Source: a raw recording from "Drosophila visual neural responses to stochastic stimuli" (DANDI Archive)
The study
The authors alter ion channel expression in single cell types of the fly motion-detection circuit and ask how the timing of excitatory and inhibitory inputs relates to the speed tuning of direction-selective T4 and T5 cells. Mi1 is an excitatory medulla input to T4.

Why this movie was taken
It belongs to a set imaging Mi1 in control flies and flies with altered channel expression while visual stimuli were shown. This living female carries RNAi against the glutamate-gated chloride channel GluCl in Mi1. One grey panel shows two-photon fluorescence (930 nm) of GCaMP6f in Mi1 in the optic lobe; brighter means higher calcium. The clip is a 59.69 s excerpt (195 frames, each averaging 4 raw frames, about 0.31 s apart), so faster changes are blurred. Times assume 13 Hz; the file's series header says 3 Hz, taken to be an error. The stimulus during the clip and the spatial scale are not recorded. Stored frames appear already motion-corrected, so black margins or jumps may appear; stripes or uniform flicker are probably stray stimulus light. Contrast is fixed, bleaching uncorrected, and orientation may be rotated or mirrored.

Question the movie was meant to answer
How does calcium in Mi1 neurons change over time during visual stimulation when GluCl is targeted, for comparison with control flies?

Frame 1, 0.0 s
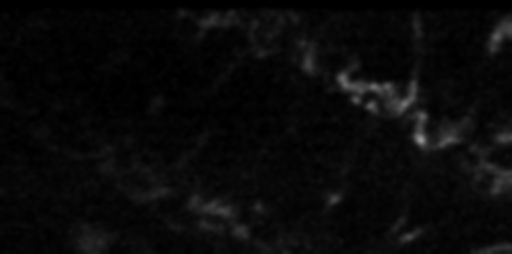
Mi1 is a columnar neuron, one per medulla column, that carries brightness-increment (ON) signals to the direction-selective T4 cells. It branches in medulla layers M1, M5 and M9-10, linked by a thin axon, and releases acetylcholine onto T4 dendrites in M10. Its main input, L1, releases glutamate, which can inhibit Mi1 by opening GluCl. Light hyperpolarises L1, glutamate release falls, and Mi1 is freed to depolarise and admit calcium. In other work, losing GluCl throughout the brain abolished Mi1's ON responses, but removing it or knocking it down in Mi1 alone left them indistinguishable from controls, so parallel pathways, including GABAergic ones, can also invert the sign (PMC6845231). The recording therefore probes mainly whether the size or timing of Mi1's response changes.

At this moment GCaMP6f shows calcium signal mainly in one row of knotted, lobed arbors, probably Mi1 branches of neighbouring columns in a single layer. A thin process leaves this row on the side away from a nearly dark gap, so the row need not be the terminal layer. A second, dimmer row lies across the gap, which a few faint processes cross, as expected where axons join two layers; which layers these are is uncertain. Most arbors are dim, so activity may be low, but one frame cannot separate calcium from differences in GCaMP6f expression or focal depth. Changes within the same arbor will tell.

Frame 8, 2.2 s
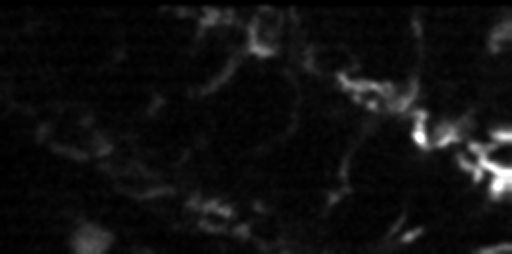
Calcium rises in several Mi1 columns at once, most strongly in the branched arbor at the far end of the main row. That arbor was barely visible at first and is now about five times brighter and the brightest in view. The large lobed arbor nearby responds too: its knot jumps to saturation at 0.6 s, sinks by 1.2 s and is now more than twice its starting level. A third arbor, further along the row, brightens mainly after 1.5 s, together with the neurite leaving it. The dimming at 1.2 s affects nearly everything, so a focus or excitation change is as likely as shared inhibition.

The rises are shared but unequal, as expected if several cells depolarise together and admit calcium through voltage-gated channels to different degrees. Stripes of stray stimulus light, nearly absent in the first frame, run through the rest, so the screen may have changed just as the rise began. If so, Mi1 is still excited despite GluCl RNAi, through residual GluCl or other inputs. Processes crossing the gap are now clearer, supporting the two-layer reading, but a small focal shift may contribute.

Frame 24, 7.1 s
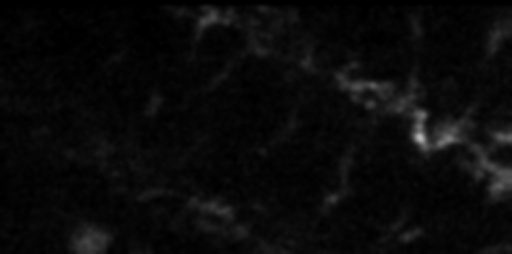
Calcium falls back in most of the Mi1 columns that had risen, so these cells are probably repolarising and clearing calcium through pumps and exchangers. The far arbor is high until about 3.7 s, then loses about two thirds of its signal by 7.1 s. The lobed arbor follows a different course: it peaks near 3.4 s, dips at 4.3 s, regains nearly its full height by 6.5 s and only then begins to fall, so it now outshines its far neighbour, reversing their order at 2.2 s. The arbor with the thin neurite has almost faded away with that neurite.

From about 5.5 s the striped stray light gives way to unstriped light of changing brightness, so the screen probably switched from a steady to a fluctuating picture. The brief brightening of most columns at 5.8-6.5 s falls where that light is strongest, as an ON cell would respond, though focus and excitation may add to the shared changes. No common factor easily explains the reversed ranking, and the rebound argues against bleaching alone. GCaMP6f itself usually decays within about a second, so the slower fall of the far arbor probably reflects changing input or slow calcium clearance. Whether GluCl loss prolongs it needs control flies.

Near 3.7 s several processes crossing the gap brightened together with arbors in both rows, strengthening the reading of axons linking two layers.

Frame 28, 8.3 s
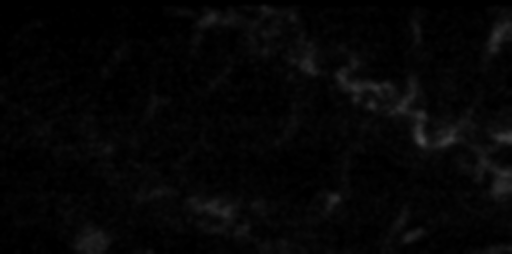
Calcium keeps falling across the Mi1 columns, and the lobed arbor, which had recovered at 6.5 s, now loses most of what is left. It holds briefly at 7.1-7.4 s, then drops by about two thirds by 8.0 s and stays low at 8.3 s, hardly brighter than the far arbor. A fall this quick is near what GCaMP6f decay allows, so these cells probably repolarised and calcium entry stopped.

The fall is shared: the far arbor halves, the arbor beside the lobed one loses about 40%, and the second row and soma-like body dim as well. Stray stimulus light is low at 7.4-7.7 s and lower still at 8.3 s, so less excitation from a darker screen is a reasonable cause for an ON cell. The tissue also shifts slightly at 7.7 s, and a change of focus could exaggerate the loss. No cell-specific repolarisation needs to be assumed, and nothing ties the fall to GluCl loss.

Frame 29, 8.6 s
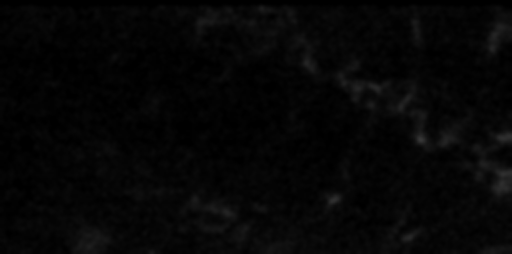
Calcium probably reaches its lowest point so far in most Mi1 columns, because the cells receive little excitation. Stray stimulus light has just fallen to about half its average, at 8.3 s, and the lobed arbor and its neighbour each lose roughly another third of their signal within the next 0.3 s, as ON cells should after a darkening. Faint processes in the gap and parts of the second row fade too.

The loss is uneven: the curved link across the base of the lobed arbor nearly disappears while a knot beside it persists. Calcium clearance can differ between thin and thick neurites, but such patchy loss also fits a small focal shift. The far-end arbor, already near its floor, hardly changes, so a uniform drop in excitation light is an incomplete explanation. Nothing here isolates an effect of GluCl RNAi.

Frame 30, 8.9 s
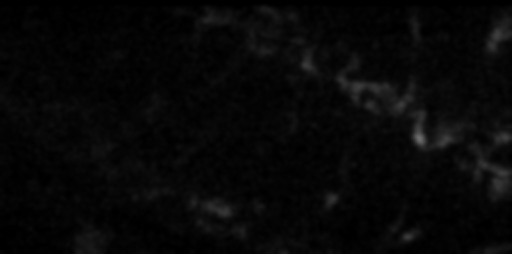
The lobed Mi1 arbor regains signal in a single step, more than doubling, probably because renewed depolarisation lets calcium back in. Its knot and the limb above it brighten clearly, and the curved link across its base returns with the second lobe. The neighbouring arbor refills and patches of the second row brighten a little, while the far-end arbor gains only slightly.

GCaMP6f rises within a few hundred milliseconds, and stray stimulus light has been recovering since its 8.3 s minimum, so several ON cells could be recruited together by a brightening screen. The low at 8.6 s would then be a brief trough rather than a lasting loss of activity. A return of the focal plane could also restore faint branches, so calcium and focus may both contribute. One recovery step says nothing specific about GluCl loss.

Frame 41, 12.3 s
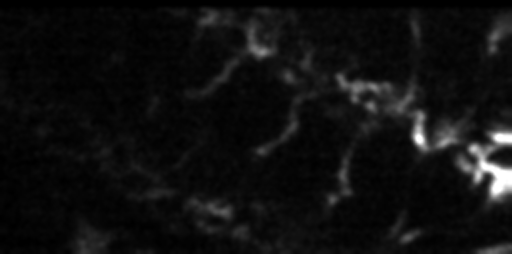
Calcium rises strongly again in the far-end Mi1 arbor, probably because that cell depolarises and calcium enters through voltage-gated channels. First, a brief general brightening at 9.5 s follows a peak in stray stimulus light at 9.2 s and fades by 10.2 s after that light drops, as a short ON response would. At about 10.2 s the light becomes steady and striped again. The far arbor begins to climb within about 0.3 s of this switch, has tripled by about 11.4 s and surges by 12.3 s until its core saturates. The lobed arbor rises less and less evenly until that last step, when it nearly doubles together with the arbor bearing the thin neurite.

Focus alone explains this poorly: outlines at 9.5 and 11.7 s are similar, yet the far arbor is brighter at 11.7 s while the lobed one is slightly dimmer. Three processes in the gap, faint at 9.5 s, are now distinct, as expected if depolarisation spreads along axons, although the second row gains little.

The first rise of the far arbor also came with striped light, so this cell is probably driven by the steady phase of the stimulus. Mi1 can evidently still generate large calcium rises under GluCl RNAi; whether their size or timing is altered needs controls.

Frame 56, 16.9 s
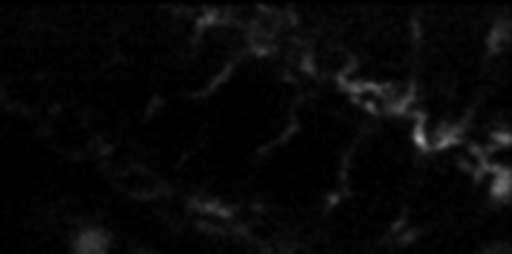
Calcium stays high for about three seconds in several Mi1 columns, then drops quickly, probably because depolarisation ends and pumps and exchangers clear calcium. The far-end arbor fluctuates around a high level, its core saturating on and off, while the lobed arbor, the thin-neurite arbor and the axons crossing the gap keep climbing until 15.1-15.4 s. The stray light is steady and striped throughout this plateau.

At 15.4 s the stripes end and the light turns unsteady: bright at 15.4 s, then dark at 15.7 s. Within 0.3 s of that darkening all three arbors lose a third or more of their signal. They hold while the light returns at 16.0-16.3 s and fall again by 16.9 s, when it is dark once more. This fits ON cells following a fluctuating screen, with calcium cleared within a few tenths of a second after each loss of drive.

The second row and the rounded, soma-like body also brighten near 15.4 s and then dim, so excitation or focus contributes. Yet both end near their 12.3 s levels while the far arbor and axons end far lower, favouring a real calcium decline. This fast fall makes inherently slow calcium clearance a less likely cause of the earlier three-second decline. Whether GluCl RNAi shapes the plateau remains untested here.

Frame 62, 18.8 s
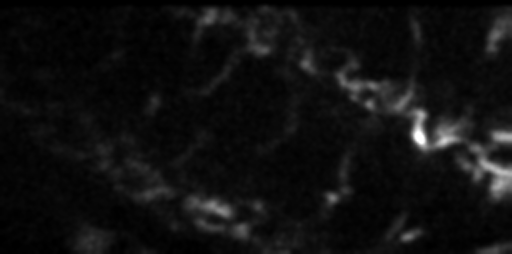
Calcium surges together in many Mi1 columns, as renewed depolarisation opens voltage-gated channels. First nearly everything dims until 17.5 s, after dark stray light at 16.9 s, then rebounds by 17.8 s as that light recovers. Signal changes little until 18.8 s, when the lobed arbor's knot doubles to saturation within one step, fast enough for a GCaMP6f rise. The far-end arbor more than doubles in the same step, and the mid-row and thin-neurite arbors, the axons in the gap and the second row gain about 50% or more. Stray light had brightened by 18.5 s, so this is probably a shared ON response, not activity of one column.

The knot and the limb above it keep almost the same outlines from 18.5 to 18.8 s, and the soma-like body does not brighten in parallel, so neither focus nor excitation readily explains the whole jump.

The lobed arbor now peaks highest, whereas the far arbor dominated for much of the steady phase, so the two columns probably weigh the two stimulus phases differently. Mi1 can follow a changing screen under GluCl RNAi, but one rise cannot reveal an effect of the knockdown.

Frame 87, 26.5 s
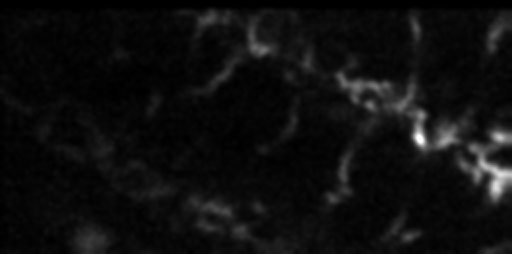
Calcium rises again to a long high in the far-end Mi1 arbor, probably because that cell depolarises as the screen becomes steady. After 18.8 s most columns fade to a low near 19.4-19.7 s. Striped, steady stray light returns by 20.6 s; within about a second the far arbor more than doubles, and by 21.8 s it saturates over a wide area. It stays high, with dips, until 25.8 s and eases by 26.5 s, after the stripes end near 25.5 s. The lobed arbor rises with it to a peak at 21.5-21.8 s, then falls to about half that by 24.3 s while the far arbor remains bright, and partly recovers. Focus or excitation cannot easily produce that divergence between neighbours.

Three axons in the gap also strengthen, clearest at 23.7-25.2 s, and the thin-neurite arbor builds more slowly to its peak at 25.2 s. However, much of the second row nearly vanishes by 22.8 s and a different stretch emerges at 24.0 s. Those opposite changes probably include a focal shift, which may also have brought axons into view.

This is the third far-arbor high, about 10 s after the second, and each has come with striped light. Recurring stimulus drive is therefore likely, though stimulus-locked tissue movement could contribute. Mi1 activity persists under GluCl RNAi, but its normality remains untested.

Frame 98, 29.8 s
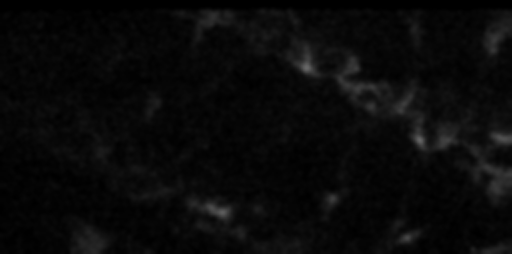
Calcium is probably falling in several Mi1 columns as they lose drive and stop admitting calcium, but at different times. The thin-neurite arbor and its neurite fade first, losing over 40% within 0.6 s. The far-end arbor holds until 27.4 s, then loses nearly half its signal in one step at 27.7 s, just after a dark moment in the now-unsteady stray light, and declines on to 29.8 s. The lobed arbor drifts down, rebounds at 28.9-29.2 s after that light brightens, and falls from 29.5 s, when most of the main row dims with it. That last fall has no matching darkening of the stray light, so other causes are possible.

The second-row patch and soma-like body hold up much better, so a uniform excitation drop is unlikely. Between the thin-neurite arbor and the row's middle, however, a small arbor strengthens and gains a looped outline. The thickest axon in the gap fades while a knot at its end persists. Another column could be activating, as some Mi1 cells may prefer a fluctuating screen, and thin axons may clear calcium faster, but such changes also fit a focal shift.

The far arbor's third high has thus ended after the steady light did. Nothing separates lost input from active inhibition, or isolates a GluCl RNAi effect.

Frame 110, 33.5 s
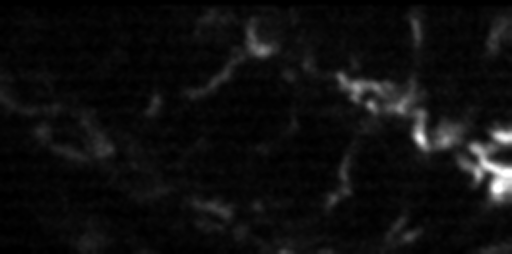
Calcium rises again in the far-end Mi1 arbor, probably because that cell depolarises when the screen becomes steady. Striped stray light returns at about 30.5 s, and the arbor starts to climb at once. It doubles by 31.4 s, holds for about a second, reaches a first peak at 32.6 s, dips, and peaks again at 33.5 s, when its core saturates. The lobed arbor rises only in brief single steps and sits near half its earlier highs in between, so a uniform excitation change cannot explain the far arbor's gain.

Focus clearly contributes elsewhere. The thin-neurite arbor, its neurite and an axon in the gap re-emerge, mostly in the last 0.3 s, while the looped arbor beside them has faded, the soma-like body has dimmed, and the second row loses one stretch and gains another. This reverses the exchange of 26.5-29.8 s, so either the focal plane moves with the stimulus cycle or these cells respond oppositely to its two phases.

This fourth far-arbor high begins about 10 s after the third did, again with striped light, which supports recurring stimulus drive. Large Mi1 signals persist under GluCl RNAi, but controls must judge their size.

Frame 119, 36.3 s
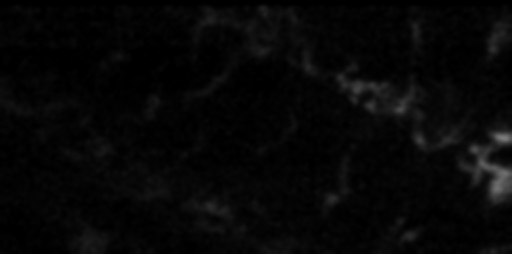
Calcium stays high in the far-end Mi1 arbor for about two more seconds and then falls, probably as the cell loses drive. Nearly all columns dim at 33.8 s, ending the one-frame peak of 33.5 s. By 35.4 s the far arbor, the mid-row arbor and the thin neurite have regained most of that peak, but the lobed arbor's knot returns to the low level it had before 33.5 s and stays there with nearly the same outline. Its 33.5 s brightening was therefore a flicker on a low baseline, and this cell contributes little to the fourth high. Neither uniform excitation nor focus readily explains the difference.

The stray light turns unsteady at about 35.4 s and darkens at 36.0-36.3 s. By 36.3 s the far arbor loses about 40% within one step and both rows dim, as expected of ON cells when the screen goes dark. At 35.7 s arbors and axons blur, and the thin-neurite arbor's hook gives way to a faint, patchy outline while the soma-like body persists, so a focal shift contributes too.

Mi1 columns still vary independently under GluCl RNAi, but the decay cannot be tied to the knockdown without controls.

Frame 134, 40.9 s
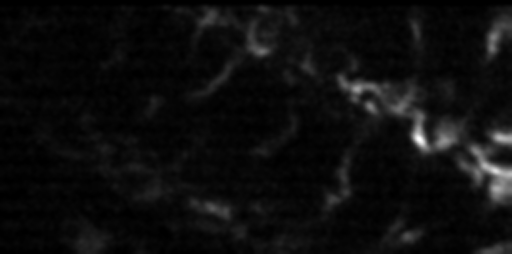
Calcium surges almost together in several Mi1 columns after a quiet spell, probably as the cells depolarise and voltage-gated channels open. First the far-end arbor sinks to a low by 36.6 s. Most of the main row stays dim under unsteady, often dark stray light, except for a brief shared brightening at 37.5 s when that light is stronger, and reaches a floor at 40.0-40.3 s. Then, in a single 0.3 s step at 40.6 s, the lobed arbor's knot rises more than fivefold and the far arbor fourfold, and the mid-row arbor, the thin-neurite arbor and axons crossing the gap strengthen. Stray light brightens and becomes steady and striped in the same step.

The lobed arbor keeps much the same outline through this jump, so neither focus nor excitation readily explains it all. Focus probably helps, though: small tissue shifts mark 38-40 s, and an axon that had faded to its end knot first brightens at that knot and then, by 40.9 s, along its length.

A darker screen followed by a steady brighter one would be a broad light increment and could recruit these columns together. The surge comes about 10 s after the previous far-arbor rise began, matching the alternation of the stray light. Mi1 still responds in concert under GluCl RNAi; controls must judge its strength.

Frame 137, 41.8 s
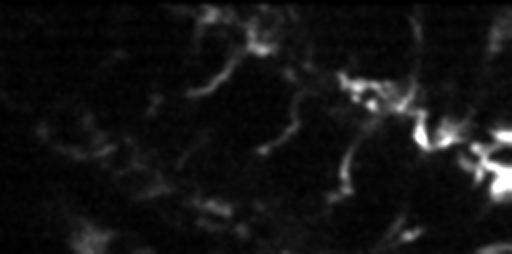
Calcium probably climbs further in many Mi1 columns together, as the shared depolarisation that began by 40.9 s strengthens. After a slight dip at 41.2 s, the far-end arbor's lower lobe is already brighter at 41.5 s, while the lobed arbor's knot has only regained its level. Within the next 0.3 s both saturate, the second lobe brightens, and the thin neurite and axons crossing the gap strengthen along their length, as expected if depolarisation reaches both layers.

The second row and soma-like body also brighten, so excitation or focus may inflate the surge. A process beyond the main row, near the far end, dims instead, arguing against a uniform excitation change, and sharper outlines at 41.8 s suggest some refocusing. Yet the knot keeps its shape as it brightens, favouring a real calcium component.

The broad recruitment fits common input better than one column's activity. Mi1 remains strongly responsive under GluCl RNAi, but saturation hides the peak, limiting any comparison with controls.

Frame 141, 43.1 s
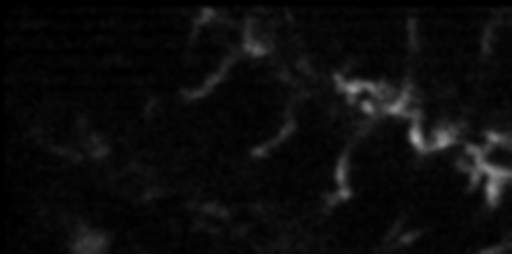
Calcium is probably falling together across many Mi1 columns as the shared depolarisation weakens, calcium entry slows, and pumps and exchangers clear the ion. The knot of the lobed arbor and the far-end arbor are still saturated at 42.2 s and begin to fade by 42.5 s. By 43.1 s the far arbor has lost about 60% of its signal and the knot about half, while the mid-row arbor and the axons in the gap have lost only about a third. That pace is near what GCaMP6f decay allows and resembles the fast fall near 16 s, again arguing against inherently slow clearance.

The drop at 42.8 s comes with blurring, and the tissue is displaced at 43.1 s, so movement contributes. By 43.1 s, however, the branches are crisper again and the main arbors are dimmer still, so defocus alone is a poor explanation. The second row fades earlier, from 42.2 s, while one axon in the gap briefly strengthens, which suggests some focal change. The soma-like body also dims, so lower excitation may exaggerate the loss.

Stray light stays striped and steady, so this fall does not mark the end of the steady stimulus phase. It could be adaptation after an initial response: in other work Mi1's calcium response to a five-second flash peaks and then settles to a plateau within two seconds (PMC6845231). Withdrawn excitation and active inhibition cannot be told apart, and no effect of GluCl RNAi can be identified.

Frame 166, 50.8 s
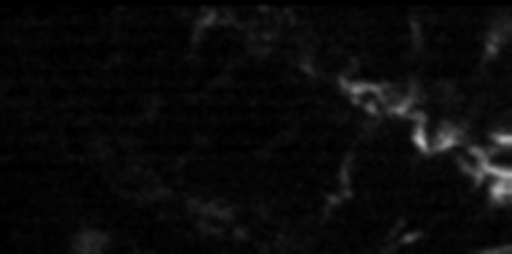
Calcium stays high in the far-end Mi1 arbor for two more seconds, then drops, and the lobed arbor takes over as the brighter column, as separate cells depolarise and recover with the stimulus. The 43.1 s low was brief: the far arbor nearly doubles by 43.4 s, and its lower lobe saturates repeatedly until 45.5 s while stray light stays striped. At 45.8-46.2 s the tissue jumps, pushing part of this arbor out of view, just as the light turns unsteady. Back in place at 46.5 s, most columns sink by 47.1 s and again by 48.3 s.

The lobed knot then saturates twice, at 49.5 and 50.2 s, with a dip between. Stray light is bright at 49.2-49.5 s, weaker at 49.8 s and bright again at 50.2 s, so the columns probably follow the screen. The far arbor rises only partly with it. At 50.8 s striped light returns, and the lobed arbor falls while the far arbor's lower lobe rises and again leads. With similar main outlines, a uniform excitation change cannot explain this swap.

The thin-neurite arbor barely recovers during the unsteady light, while the looped arbor reappears, repeating the earlier exchange; a stimulus-locked focal shift or opposite preferences could cause it. Mi1 columns respond unequally under GluCl RNAi, but the knockdown's effect stays untested.

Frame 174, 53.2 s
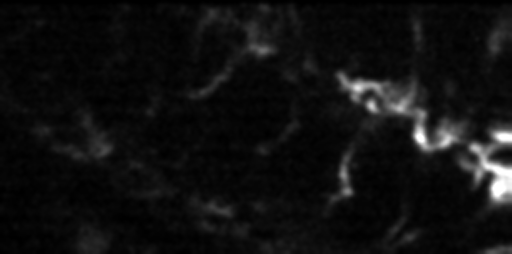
Calcium climbs to another high in the far-end Mi1 arbor and later in its neighbours, as renewed depolarisation opens voltage-gated channels. Stray light has been striped and steady since about 50.8 s. The far arbor is already high at 51.1 s, edges upward and saturates across its lower lobe by 52.9 s. The lobed arbor instead brightens at 51.1 s, subsides by 52.3 s, then rises again with its second lobe by 52.9-53.2 s, and the axon with the end knot strengthens along its length. The main outlines barely change and the soma-like body hardly brightens, so neither focus nor excitation readily explains the whole rise.

The thin-neurite arbor recovers later, mostly from 52.6 s. Its neurite lengthens toward a second-row stretch that emerges from 52.3 s, with a faint segment between them. They may belong to one Mi1 cell spanning both layers, but continuity is not visible, and refocusing may help them appear.

The far arbor has again risen with the striped light, about 10 s after the 40.6 s rise. Recurrent, stimulus-locked Mi1 activity persists under GluCl RNAi, but its strength relative to controls remains unknown.

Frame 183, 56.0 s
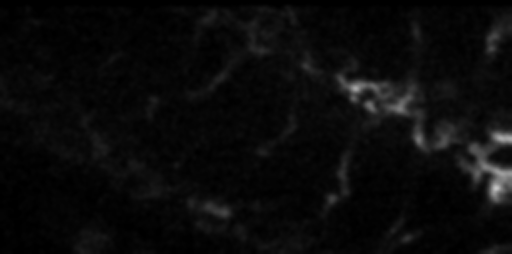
Calcium falls first in the lobed Mi1 arbor and only later in the far-end arbor, as the two cells lose drive at different times. Both are still saturated at 53.5 s and dim and blur with most of the field at 54.2 s. When the field sharpens by 54.8 s, the lobed arbor's knot stays well below its earlier level, so defocus alone does not explain its fall. The far arbor instead returns to nearly nine tenths of its peak at 54.8-55.4 s.

The far arbor then drops by about 40% between 55.4 and 56.0 s. Stray light loses its stripes at 55.7 s, so this fall probably belongs to the end of the steady stimulus phase. It is not uniform: the mid-row arbor hardly changes, and the second-row patch and the process beyond the main row strengthen, while the thin-neurite arbor becomes patchy and its neurite fades. A uniform excitation drop cannot do this; a recurring focal shift, or cells with opposite stimulus preferences, probably adds to it.

The lobed decline spans over two seconds, mostly within the steady phase, whereas the far arbor falls within 0.6 s, so Mi1's decay varies between columns and episodes. GluCl RNAi alone cannot account for that variation within one fly.

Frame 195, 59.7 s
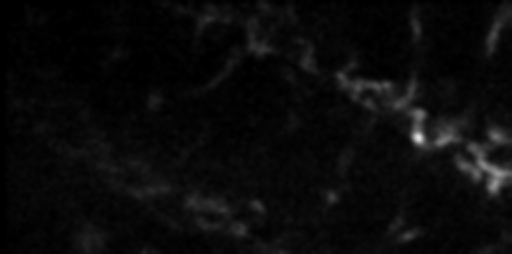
Calcium rises twice in many Mi1 columns, most clearly in the lobed arbor, as the cells depolarise and voltage-gated channels open. After most columns dim at 56.3-56.6 s, the knot of the lobed arbor jumps to saturation at 56.9 s and its second lobe brightens, and the far-end arbor and second row rise in the same step. Unsteady stray light brightens over 56.6-57.2 s, so this is probably a shared ON response.

The following fall is harder to read, because the tissue shifts from 57.2 s, the field smears at 57.8 s and returns with changed outlines. The mid-row arbor thins and now appears to join a neurite running away from the gap, while the axon fades to its end knot. These changes fit a focal shift. Signal is low by 59.1 s, after dark stray light at 58.5 s. By 59.4-59.7 s, as that light recovers, the lobed knot nearly doubles with almost its 59.1 s outline, the far arbor gains about half and the mid-row arbor less, again a shared but unequal rise.

Over the whole clip, during unsteady light, Mi1 signal follows stray-light changes after about 0.3 s, positively, as an ON cell should. Mi1 under GluCl RNAi therefore probably still responds to light; whether its size or timing is altered needs the stimulus record and control flies.

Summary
Mi1 neurons carry ON signals through the medulla columns to T4. L1 glutamate can inhibit Mi1 through GluCl; light reduces that release, so Mi1 depolarises and calcium enters. In this GluCl RNAi fly, Mi1 calcium rose and fell with a stimulus cycle of about 10 s that stray light reveals: about 5 s of steady, striped light, probably a steady grey screen, alternating with about 5 s of unsteady light of similar mean, probably flicker. The steady phases began near 0, 10.2, 20.5, 30.5, 40.5 and 50.7 s. In all six the far-end arbor climbed to a high, on average 2.7 times its level in the later flicker phases, and it fell back within about one to three seconds after each ended. The lobed arbor changed less, 1.6 times. During flicker most columns shared fast rises and falls, such as the lows at 8.6 and 17.5 s and the rises at 18.8, 49.5 and 56.9 s, which tended to follow stray light by about 0.3 s. The broadest event began at 40.6 s and peaked near 42 s; its drop at 43.1 s was brief. Depolarisation and calcium clearance probably drove the main changes, but focal shifts and tissue movement contributed, most clearly at 26.5-33.5, 45.8-46.2 and 57.8 s.

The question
Partly. When GluCl is targeted, Mi1 calcium probably still follows light: in the flicker phases the main-row arbors correlate with stray light at a lag of one frame, about 0.3 s (r about 0.5), less at zero lag and not when light comes after. Large rises also recur with every stimulus cycle. This agrees with other work in which GluCl knockdown in Mi1 alone left ON responses like controls, whereas loss throughout the brain abolished them (PMC6845231). Residual GluCl or parallel, partly GABAergic pathways could carry the response. Whether its size or timing changed is not settled. A control fly of the same dataset shows the same stimulus alternation, and several of its arbors are brighter during flicker while a few are dimmer; another GluCl RNAi fly also appears brighter when its stripes are absent. The opposite slow preference of this fly's main row is therefore not a consistent knockdown effect. Stray light is only a proxy for the stimulus, and saturation, averaged frames, focal shifts and the lack of a knockdown measure limit amplitude and timing.

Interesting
First, neighbouring columns exchanged dominance with the stimulus: from 1.5 s after each switch, the far-end arbor was on average brighter than the lobed arbor in all six steady phases, and the lobed arbor brighter in all six flicker phases. They may sample different parts of the screen, adapt differently or differ in knockdown. I am fairly confident of the swap, but unsure why. Mapping receptive fields in a volume, with a calcium-independent reference fluorophore, would test this.

Second, the second-row patch and the small looped arbor were on average dimmer in the steady phases, opposite to the main row and its axons. Cells or compartments may prefer flicker, as some arbors of the control fly do, or the brain may move in depth with the stimulus. Confidence is low to moderate. Volume imaging with sparse labelling of both layers could decide.

Third, falls were quick when stray light darkened, within about 0.3 s near 16, 27.7 and 36.3 s, but some declines took two to three seconds (3.7-7.1 and, in the lobed arbor, 53.5-56.0 s). Slow ones may reflect adaptation or lingering input rather than slow calcium clearance, or focal drift. Confidence is low. Repeated brief flashes in control and RNAi flies, with motion tracking and unsaturated peaks, would test this.

